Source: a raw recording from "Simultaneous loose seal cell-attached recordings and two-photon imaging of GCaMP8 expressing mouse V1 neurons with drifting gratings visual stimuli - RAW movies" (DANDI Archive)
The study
Layer 2/3 neurons of mouse primary visual cortex were made to express calcium sensors by AAV injection (synapsin promoter). In lightly anaesthetised mice, somata and neuropil were imaged by two-photon microscopy while a loose-seal pipette recorded one neuron's action potentials and drifting gratings were shown to the opposite eye.

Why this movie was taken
It is one of many such recordings, collected to compare sensor fluorescence with spikes; it was not chosen for what it shows. The sensor is jGCaMP8f, brighter when calcium rises; depth about 113 µm. Top panel: fluorescence. Bottom: dF/F of the same field against each pixel's 25th percentile in the clip, -16.7% (black) to +94.1% (white). The pipette-recorded neuron, putatively pyramidal, is about 50% from the left and 49% from the top of each panel. Pixels 0.39 µm. The clip covers 0-32.79 s in 201 frames, each averaging 20 raw frames taken at 122 Hz (about 0.16 s), so faster changes are blurred. Smoothed; no motion or bleaching correction. Gratings (1 Hz): 270° 1.8-3.8 s, 360° 5.8-7.8, 135° 9.8-11.8, 180° 13.8-15.8, 225° 17.8-19.8, 180° 21.8-23.8, 25.8-27.8 and 29.8-31.8.

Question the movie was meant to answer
How quickly and reliably does fluorescence report action potentials, and does anything in the field change with the gratings?

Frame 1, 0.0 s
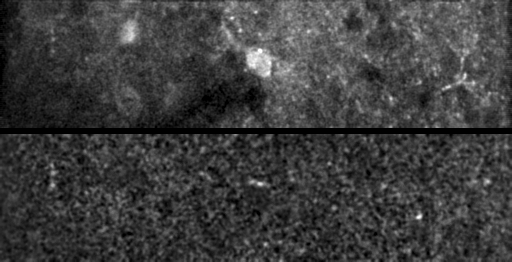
This is a patch of layer 2/3 in mouse visual cortex, where pyramidal neurons and interneurons sit in a felt of dendrites, axons and synapses. Each action potential opens voltage-gated calcium channels; the entering calcium binds jGCaMP8f, which brightens within milliseconds and dims as calcium is buffered and pumped out. Synaptic input can also raise calcium locally in dendrites and spines. The gratings will test whether drifting edges of particular orientations drive these cells, while the pipette supplies the true spike times.

The recorded neuron stands out with a bright soma and a process, probably a dendrite, curving away from it. A second soma is bright, a fainter one is ring-shaped because the sensor is largely kept out of its nucleus, and a branched neurite shines on the far side of the recorded cell. Dark gaps are probably blood vessels and unlabelled cell bodies.

No grating is on yet, and most of the tissue is near its resting calcium level. The recorded soma shows no body-wide rise. The thin strip at its edge is brighter than the soma itself, so it is probably a separate axon or dendrite lying against the cell. One small spot in the neuropil is well above baseline, possibly a spontaneously active bouton or spine, though one frame cannot settle that.

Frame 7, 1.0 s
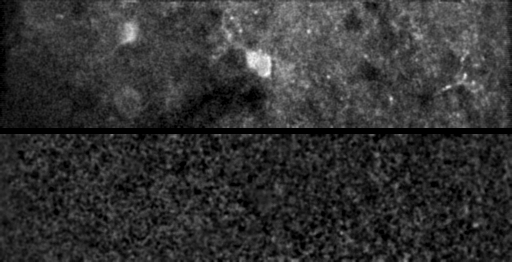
Calcium rises spontaneously in small processes while the recorded cell body stays quiet; the first grating is still ahead. The branched neurite brightens along its length by 0.2 s, peaks around 0.3 s, then fades to near baseline by 1.0 s. Such a shared rise suggests back-propagating spikes or a local dendritic event. jGCaMP8f falls faster than this after single spikes in other work, so calcium entry was probably repeated or prolonged, or clearance was slow.

The neuropil spot beside it stays raised until about 0.5 s, which supports real activity in a bouton or spine over noise. Another spot peaks at 0.7 s, so these sites are not firing as one.

A row of beads leading to the recorded soma lights briefly at 0.3 s, perhaps an axon with boutons or spines on its dendrite. The row meets the soma-edge strip, which fades smoothly from about 40% above rest to baseline by 0.7 s while the soma stays flat, as expected of calcium clearing from a separate contacting process. The soma shows no body-wide transient, and the pipette counts no spikes here.

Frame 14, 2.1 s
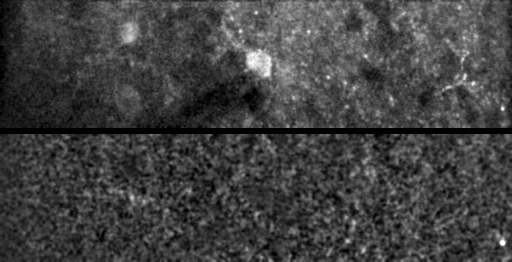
The recorded neuron fires as the 270° grating appears: the pipette counts three action potentials at 1.8 s, and calcium rises across its whole soma by about 8% in that frame, then clears by 2.1 s. Visual signals need some tens of milliseconds to reach cortex, so this burst may be spontaneous or a very early response; the spike time, given to 0.1 s, cannot say which.

The neuropil follows, climbing from about 5% below its resting level at 1.8 s to 8% above it at 2.1 s over much of the field. Many axons and dendrites rising together fits visual input; in other work under light anaesthesia, neuropil answers gratings more reliably than single cells do (PMC5519560). One onset cannot prove the link.

Local events are clearer. A spot beside the branched neurite builds from 1.0 s, peaks near 1.6 s and is almost gone by 2.0 s, so this bouton or spine was active mainly before the grating. Another spot lights only at 1.6 s. One at the field's far edge, faint at 2.0 s, is very bright at 2.1 s, and a spot beneath the second bright soma jumps in the same frame, so the two may share an axon or a common input.

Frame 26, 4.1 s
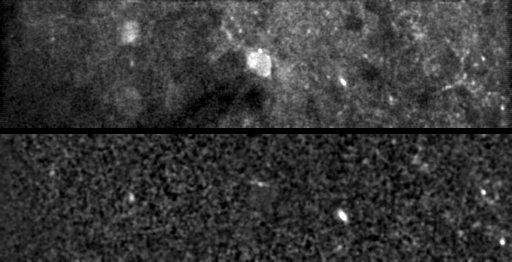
The recorded neuron fires its largest burst during the 270° grating: the pipette counts four action potentials at 2.9 s, and its soma brightens by about 17% at 3.0 and 3.1 s, falling to 9% by 3.3 s. A single spike at 3.9 s, just past offset, adds no visible step, so this recording reports bursts but not that lone spike. The three firing times lie about one second apart, the grating's 1 Hz cycle, which suggests locking to the passing bars, though three events could match by chance.

The broad neuropil rise peaks near 2.3-2.6 s and fades from about 3.1 s with the grating still on, as in an onset-weighted visual response.

The far-edge site and the spot beneath the second soma, some 145 µm apart, rise, dip at 3.6-3.8 s and recover at 3.9 s together, so they are probably boutons of one axon or of axons driven alike. The soma-edge strip and a vertical row of beads about 80 µm from it also rise together through the grating and decline by 4.1 s, which fits visually driven fibres. A curled process on the branched neurite's side is raised over part of this period.

A short process flares at 4.1 s, after offset, but it was already faintly active at 3.6 s, so this need not be an off response.

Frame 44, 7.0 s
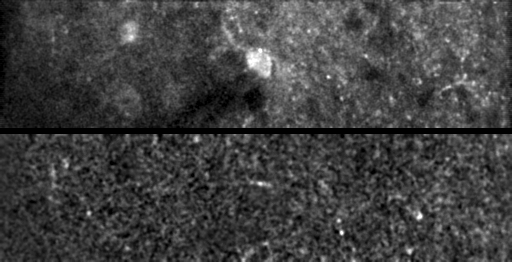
Calcium activity passes between small processes across the gap between gratings, and a different set is active once the 360° grating starts at 5.8 s. The short process that flared at 4.1 s is dim by 4.6 s. The far-edge site and the spot beneath the second soma decline together over about a second, reaching baseline near 5.2 s; that is slow for jGCaMP8f, so their firing probably tapers off. The branched neurite rises along its branches at 4.4-4.6 s with no grating on, retains calcium in one limb at 5.1 s and is at baseline by 5.6 s; this repeats its spontaneous event.

One probable bouton or spine, quiet at 5.6 s, is bright at 6.1, 6.6 and 7.0 s, as expected of grating drive. It is the same site that was active before any grating at 0-0.5 s, so it can also fire unprompted. The neuropil is still quiet at 6.1 s and rises slightly only by 7.0 s, which weakens my onset-weighted reading. The soma-edge strip and the vertical row of beads climb together again from 6.4 s, the second grating in a row, so these fibres are probably visually driven. The recorded soma shows no clear body-wide transient, and the pipette counts no spikes.

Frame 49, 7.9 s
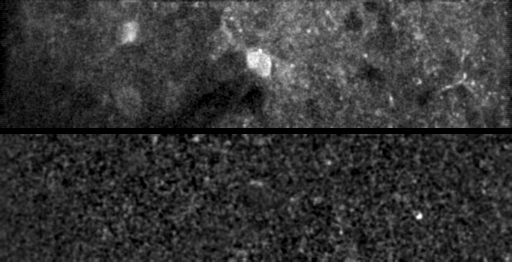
The neuropil's calcium rise peaks near 7.2 s, mainly around the branched neurite, and subsides by 7.5 s, before the 360° grating ends. As with 270°, it does not track grating duration. The branched neurite joins in faintly at 7.2-7.4 s, so its activity is not confined to blank periods.

Individual sites keep their own timing. The probable bouton or spine beside this neurite's near tip is bright through 7.4 s, falls to about half at 7.5 s, then is fully bright again at 7.7 and 7.9 s. That dip and recovery imply separate calcium entries, probably repeated spikes or synaptic events, and the signal just past offset may be residual calcium or continued activity. A site on the neurite's far side flares at 7.2 s and fades by 7.7 s. A long thin process lights only at 7.2 s and a short curved one only at 7.5 s, consistent with brief events.

The recorded soma shows no body-wide rise and the pipette counts no spikes, so this grating does not drive the cell.

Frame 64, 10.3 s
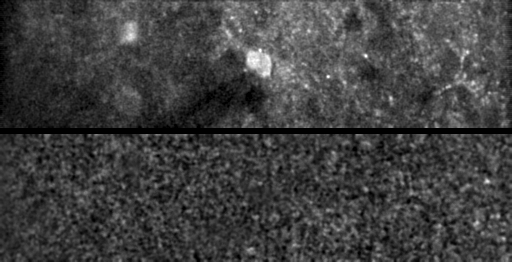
The neuropil falls to its lowest level of the clip so far, about 6% below rest near 9.2 s, and then recovers, so it is already back at rest when the 135° grating starts at 9.8 s. By 10.3 s it is about 6% above rest over most of the field. This third stimulus-associated rise is compatible with visual drive, but half of the climb came before the grating, so slow spontaneous fluctuation shares the credit.

The bouton or spine at the neurite's near tip weakens over about half a second, to 8.4 s, and is gone by 8.7 s. Calcium clears faster than that in a small process, so it probably kept firing at a falling rate after offset.

Two sites on the neurite's far side light by 9.2 s, without a grating, and stay raised at 9.5 s. At 9.8 s the upper one is still bright, while the lower one has given way to a beaded row, perhaps boutons sharing one axon's spikes. The row appears as the grating begins, probably too early to be visually evoked; parts remain faintly raised at 10.3 s.

The soma-edge strip is gone by 8.7 s and begins to return at 10.0 s, with the grating. The recorded soma shows no body-wide rise.

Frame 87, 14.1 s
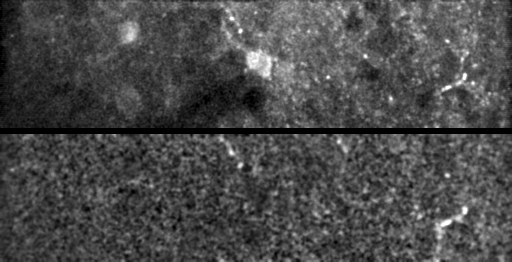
Calcium builds in one limb of the branched neurite during the blank after the 135° grating. The limb is raised by 12.8 s, stays raised through 13.8 s, and is higher still at 14.1 s, just into the 180° grating. Because this began before 13.8 s, the grating cannot have started it. The upper limb rises about half as much, which suggests local dendritic input or calcium entry more than a spike invading every branch equally.

The neuropil rises with it. After peaking at 10.5 s and falling back, it hovers about 5% above rest for the remainder of the 135° grating and dims by 12.3 s. It then climbs to about 11% at 12.8 s with no stimulus on, as large as the earlier grating-associated peaks. Spontaneous network activity can therefore produce such a rise by itself, and it is climbing again at 13.9-14.1 s.

The soma-edge strip and the vertical bead row are raised together from about 11.0 s to 12.3 s and gone by 12.8 s. This is their third grating in a row, so fibres driven by the stimulus explain them best, with the row as boutons along one axon.

Beads leading to the recorded soma are bright at 13.4 and 14.1 s, while the soma shows no body-wide rise.

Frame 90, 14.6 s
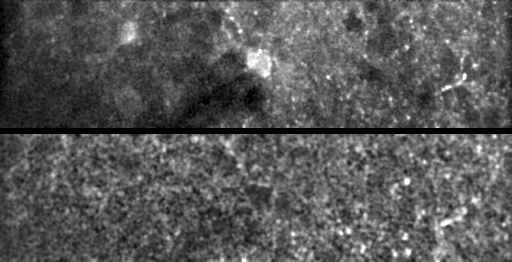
The 180° grating is accompanied by the strongest neuropil activity so far. The neuropil, already about 9% above rest at onset, reaches 26% by 14.6 s, and many small processes join it. A few sites between the recorded cell and the branched neurite light by 14.3 s, and another near the field's edge follows at 14.4 s. By 14.6 s many more, probably boutons or spines, are bright on the neurite's side, including a new spot beside a short curved process. Such a wide recruitment strengthens the case for visual drive, though the climb began before the grating and spontaneous activity may have primed it. The lag may partly reflect when the drifting bars cross each neuron's receptive field.

The neurite's limb peaks at 14.4 s and then dims slightly, as calcium entry slows. The beads leading to the recorded soma fade too.

The recorded soma brightens by only about 8%, no more than out-of-focus light from the surrounding neuropil could add, and the pipette counts no spikes, so this wave of local input does not make it fire.

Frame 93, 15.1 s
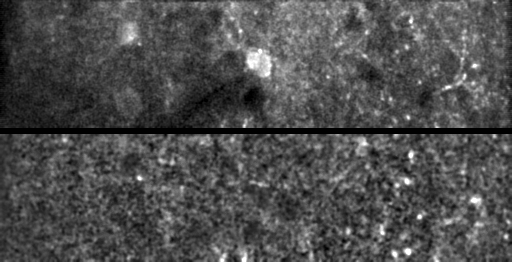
The neuropil passes its peak and begins to subside, from about 25% above rest at 14.8 s to 17% at 15.1 s, while many individual sites stay active and the 180° grating is still on. The pooled signal is thus still higher than at any earlier grating, but it is already falling while some local processes keep receiving spikes or synaptic input.

The branched neurite's limb loses calcium more slowly than a single event would: it drops by about a third between 14.6 and 15.1 s and still stands above the neuropil around it, so entry has slowed but perhaps not stopped. A site on the neurite's far side does the reverse, building from 14.6 to 14.9 s and staying high, so it is probably a separate axon or dendrite. The spot beside the short curved process stays bright throughout, a second lights at 14.9 s and persists, and another appears only at 15.1 s.

A spot beside the second soma also builds, to its brightest at 14.9-15.1 s. The soma-edge strip and the vertical bead row are raised again, their fourth grating. The recorded soma shows no body-wide rise.

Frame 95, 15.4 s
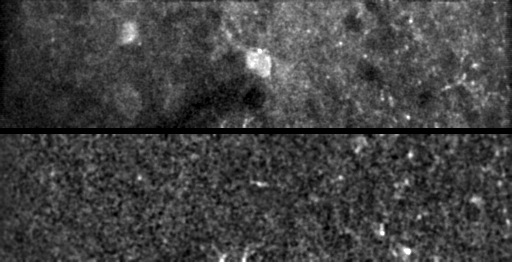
Many small processes lose calcium while the 180° grating is still on, so local activity now winds down a few tenths of a second behind the broad neuropil rise, which is down to about 8% at 15.4 s. The site on the branched neurite's far side weakens step by step at 15.2 and 15.4 s, as do several probable boutons or spines on its near side. Such a graded fall fits calcium clearance after spikes or synaptic input slow down.

Not all sites follow. A small pair of beads on the near side strengthens at 15.2 s and its lower member stays bright at 15.4 s, the brightest near-side spot keeps its level, and a separate spot nearer the recorded cell lights only at 15.2 s and is already weaker at 15.4 s, a brief event.

Both limbs of the branched neurite return to the level of the neuropil by 15.4 s. The soma-edge strip holds steady over the same frames, so these losses are real calcium clearance in some processes while others stay driven. The recorded soma still shows no body-wide rise.

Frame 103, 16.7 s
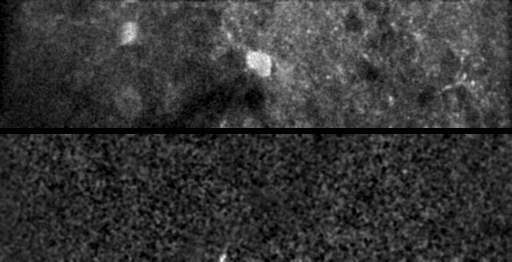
The small processes fall quiet almost together as the 180° grating ends at 15.8 s, as expected if it had been sustaining spikes or synaptic input in many of them. Most active sites on the branched neurite's side are still raised at 15.6 s, several weaker than before, but nearly all are near baseline by 15.9 s. The brightest probable bouton or spine is still strong at 15.6 s and falls to less than half by 15.9 s, so its calcium clears within a few tenths of a second once entry slows. The neuropil drops too, from about 10% above rest at 15.6 s to 2% at 15.7 s. The soma-edge strip fades later, over about half a second after offset, so its fibre probably keeps firing a little longer.

In the blank that follows, the neuropil rebounds to about 7% at 16.1-16.2 s and is back at rest by 16.7 s, a weak off response or a spontaneous fluctuation. A short process flares at 16.6 s and is gone by 16.7 s, a brief event of the same uncertain origin. Signal at the field's near edge below the recorded cell outlasts the grating, so it does not follow the stimulus. The recorded soma shows no body-wide rise.

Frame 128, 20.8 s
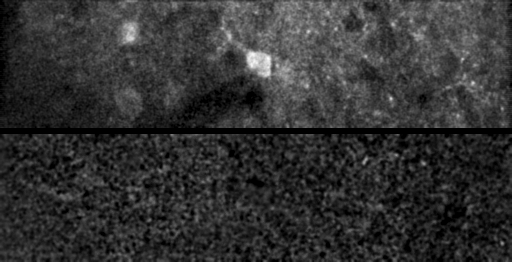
Calcium rises in a few isolated processes during the 225° grating, then in a compact patch beside the branched neurite after it ends. One probable bouton or spine is raised at 18.0 s. By 18.7 s a small group on the neurite's near side and a site beyond it, toward the field's far edge, are bright. The group is quiet by 19.5 s, but the far site stays bright to 20.0 s, just past offset, and is gone by 20.2 s, so it probably received repeated spikes or synaptic input.

This is the weakest grating so far. The neuropil makes only a brief, patchy rise near 18.4 s, about 9% on the dimmer side of the field and 3% on the other. The soma-edge strip and vertical bead row, which rose with each earlier grating, stay at rest, as direction-selective fibres would, though one presentation cannot show tuning.

The patch appears at 20.0 s, peaks at 20.2 s and is gone by 20.5 s. It is oval, about 12 by 6 µm, and fills the space beside the upper branch more than the branch itself. A cell body lying slightly out of focus would look like this, as would a tuft of fine branches sharing a local event; an off response or spontaneous firing could drive either. The recorded soma shows no body-wide rise.

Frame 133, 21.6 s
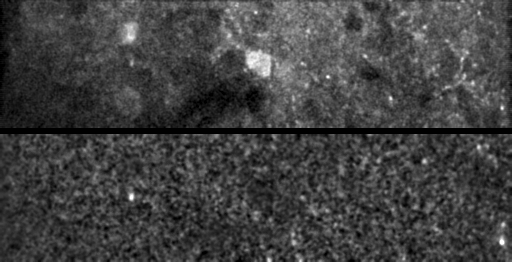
Calcium rises at several separate sites within the same sixth of a second, with no grating on, so this is spontaneous activity rather than visual drive. At 21.1 s a spot beneath the second bright soma, a far-edge site, a short process between the recorded cell and the branched neurite, and a patch on the recorded cell's curving process all light.

Their time courses then differ. The short process and the patch are gone by 21.3 s. The spot and the far-edge site, faintly up together since 20.7 s, stay raised in step through 21.6 s. They also rose and fell together during and after the 270° grating, so they probably belong to one axon, or to axons with a common drive, that is firing repeatedly. The patch may be local dendritic input or a crossing axon, since the recorded soma shows no body-wide rise and the pipette counts no spikes.

By 21.6 s the neuropil is about 8% above rest and the branched neurite has recovered from below baseline, just before the 180° grating, so any rise that follows cannot be credited wholly to the stimulus.

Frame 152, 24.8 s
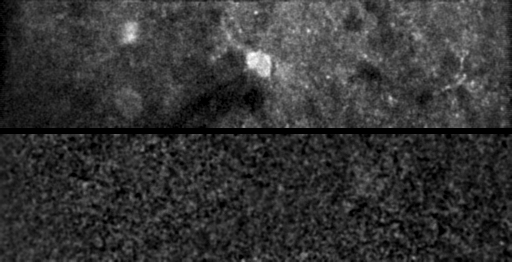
The second 180° grating drives a weaker and more broken response than the first. The neuropil stays about 8% above rest to 22.1 s, dips to 1-2% at 22.6 s, then holds at 7-13% from 23.0 to 23.8 s, roughly half or less of the first peak. Some of the same sites answer again: a bead pair toward the branched neurite is as bright as before and a process below the recorded cell brighter, whereas the spots beside the second soma and at the neurite's far side, active the first time, stay silent. Drive is therefore selective and variable from trial to trial.

The soma-edge strip and vertical bead row rise with this grating too and decay by 24.4 s, while the spot under the second soma and the far-edge site, active since before it, decline by 22.6 s. The groups run on separate schedules, one tied to the gratings and one not. Briefer sites include a short process and a spot at 23.3 s, and a patch on the recorded cell's curving process at 23.8 s.

At 24.4 s, 0.6 s after offset, a ring-shaped body between the recorded cell and the branched neurite brightens by about 40% and fades by 24.8 s: probably a neuron firing, with its nucleus dimmer. The recorded soma shows no body-wide rise.

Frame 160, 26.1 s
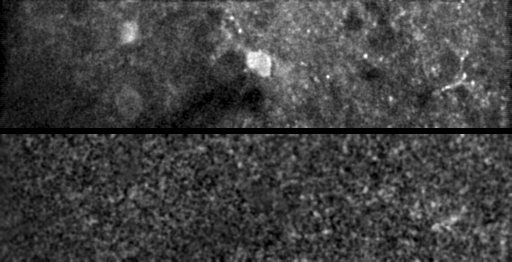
Calcium comes and goes in small processes before the third 180° grating, then rises around the branched neurite by 26.1 s, 0.3 s into it. Two neighbouring beads, probably boutons on one axon sharing its spikes, light by 25.2 s, stay bright at 25.6 s and are gone by 25.9 s, so their activity began without the stimulus. A second pair beside the neurite is faint from 25.4 s and brightest at 25.9 s, so the grating did not start that rise either.

The neurite's limb, already rising at 25.9 s, doubles by 26.1 s and the nearby neuropil brightens with it, as expected if visual drive adds to activity under way.

The spots under the second soma and at the far edge climb together from 24.9 s, peak together at 25.7 s and fall together by 26.1 s. This is their third joint episode, again starting in a blank, so the axon or shared input behind them probably bursts on its own schedule rather than with the gratings. The recorded soma shows no body-wide rise.

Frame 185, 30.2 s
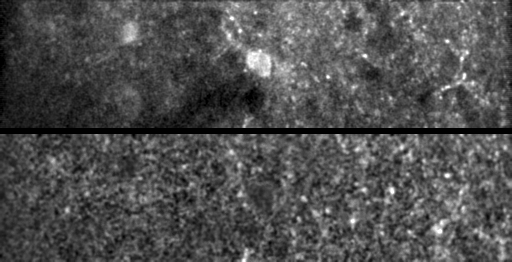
A neighbouring neuron beside the recorded cell probably fires a burst in the blank before the fourth 180° grating. Its body, barely visible at 28.9 s, is raised at 29.3 s, about 75% above rest at 29.5 s and largely recovered by 29.8 s, the clearest body-wide transient so far. The recorded soma keeps its outline and shows no such rise, so the two adjacent cells need not fire together.

The compact patch beside the branched neurite lights at 28.9 s, dims, then rises and falls in step with this neighbour, peaking in the same frame although they are about 70 µm apart. Its oval, cell-sized outline at 29.5 s favours an out-of-focus body over a local dendritic domain. Two cells firing together in a blank suggests shared spontaneous drive.

The neuropil is 8-10% above rest through the third 180° grating, as high as with the second, and is 20% above rest with many active sites 0.4 s into the fourth. All four presentations therefore raise it, by very unequal amounts. The strip and bead row rise with the third grating too. The spots beneath the second soma and at the far edge burst together again, peaking at 28.9 s in the blank.

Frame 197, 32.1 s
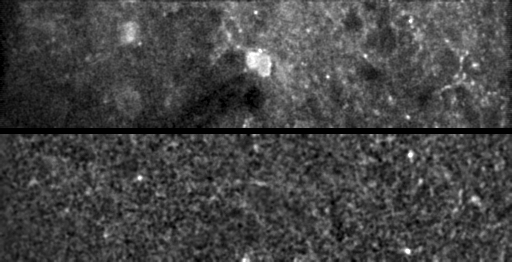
The fourth 180° grating sustains calcium activity in the neuropil for its full length: it stands about 17-21% above rest from 30.2 to 32.0 s, then halves to 10% by 32.1 s, about 0.3 s after offset. This is the longest response of the clip and weakens my onset-weighted reading.

Many of the sites that answered the first 180° grating answer again: a spot beside the second soma, two near-side spots, a site on the branched neurite's far side, the bead pair nearer the recorded cell and the process below it. Such a return of the same small processes to the same direction is the best evidence here that gratings drive particular axons, dendrites or spines. Their timing is their own: the bead pair is active from 30.2 s and fades before offset, while the far-side site builds to 31.3 s or later and weakens at 32.1 s.

The branched neurite's limb is raised to 30.5 s and declines gradually to 31.5 s. The soma-edge strip and bead row climb with the grating again. Two near-side spots stay bright at 32.1 s, as residual calcium or continued spiking would leave them. The recorded soma shows no body-wide rise, and the pipette counts no spikes.

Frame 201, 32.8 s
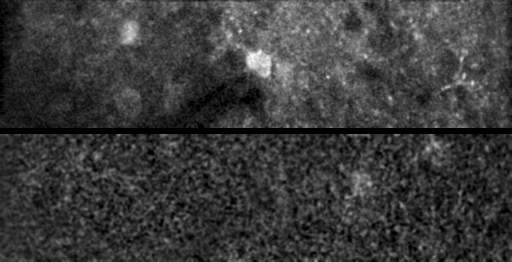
Two neurons on the branched neurite's side probably fire in turn, about half a second after the grating ends. The first, between the neurite and the recorded cell, lights at 32.3 s as a cell-sized patch with fine processes. At 32.5 s its cytoplasm forms a bright ring around a dimmer centre, probably the nucleus; by 32.6 s the centre fills, perhaps as calcium reaches sensor there, and by 32.8 s the signal has halved. A thin process below it, probably its dendrite or axon, fades by 32.6 s while the body stays bright, as expected because thin processes clear calcium faster. This is the same neuron that lit at 24.4 s, also about half a second after a 180° offset. Two events at the same delay favour an off response, but it did not visibly fire after the first and third 180° gratings, so spontaneous activity remains possible.

The second body, with a bright core, appears at 32.6 s and is fading by 32.8 s. The neighbour that probably burst at 29.5 s rises faintly at 32.6 s. The recorded soma shows no body-wide rise and the pipette counts no spikes, so it was not recruited. The small spots present at 32.1 s dim by 32.3-32.5 s as grating drive ends and calcium clears.

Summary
Action potentials and synaptic input let calcium into layer 2/3 neurons; jGCaMP8f brightens as it binds calcium and dims as calcium is cleared. The recorded neuron fired only around the 270° grating: three spikes at 1.8 s, four at 2.9 s and one at 3.9 s by pipette. Its soma rose about 8% and 17% with the two bursts and then stayed quiet. Most other activity was in small processes, with and without gratings. The neuropil followed the gratings' 4 s cycle but unevenly, peaking near 26% with the first 180° grating (14.6 s) and 17-21% throughout the fourth, against about 8-13% with the second and third and least with 225°; it also rose to 11% in a blank at 12.8 s. A strip on the recorded soma and a bead row about 80 µm away rose together with every grating except 225°. Two spots 145 µm apart burst together on a schedule unrelated to the gratings. Unrecorded cell bodies probably fired at 24.4 s, 29.5 s and 32.3-32.8 s. The field shifted sideways by no more than about 0.2 µm, so lateral displacement explains little of this; small axial shifts cannot be excluded.

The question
Speed and reliability: partly. Both bursts gave a whole-soma rise within about one 0.16 s frame, the four-spike one largest and half gone by 3.3 s; the single spike at 3.9 s gave no visible step. After 5 s there were no spikes and no comparable rise. Three firing events and 0.16 s averages cannot give rise times or detection rates.

Grating responses: yes for the neuropil and a set of small sites, with variable strength. The pattern of active sites was more alike between 180° gratings (mean correlation about 0.4, 0.56 for the first and fourth) than between 180° and other directions (about 0.15), which slow or spontaneous drift would not predict. Tuning of the recorded cell cannot be judged, since 270° came once and its first spikes may precede any visual signal.

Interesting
1. The recorded neuron fired about one second apart, at the grating's 1 Hz rate, and never with the other directions. This could be a direction-selective cell locked to the bars. Confidence is low, from three events. Test: repeat 270° many times at several temporal frequencies, aligning pipette spikes to grating phase.

2. The strip and bead row rose with seven of eight gratings (strip peaks of about 40-64%) and correlated at 0.93, while the two distant spots correlated at 0.94 yet ignored the gratings. Each pair may be boutons of one axon or of axons sharing input. Confidence is high for the timing, moderate for axons; a stimulus-linked axial shift of the first pair is possible. Test: volume imaging with a second, calcium-insensitive label.

3. One cell body lit 0.5-0.6 s after the second and fourth 180° gratings (24.4 and 32.3 s) but not after the first and third. This could be an unreliable off response or chance. Confidence is low. Test: many offsets against blank trials.

4. The patch beside the branched neurite at 20.2 and 29.5 s is cell-sized and peaked with a neighbour's burst 70 µm away, so it may be an out-of-focus body rather than a dendritic domain. The limb-only rise at 12.8-14.6 s remains the better case for confined dendritic calcium. Confidence is moderate for the shape, low for mechanism. Test: a z-stack of the traced neurite.

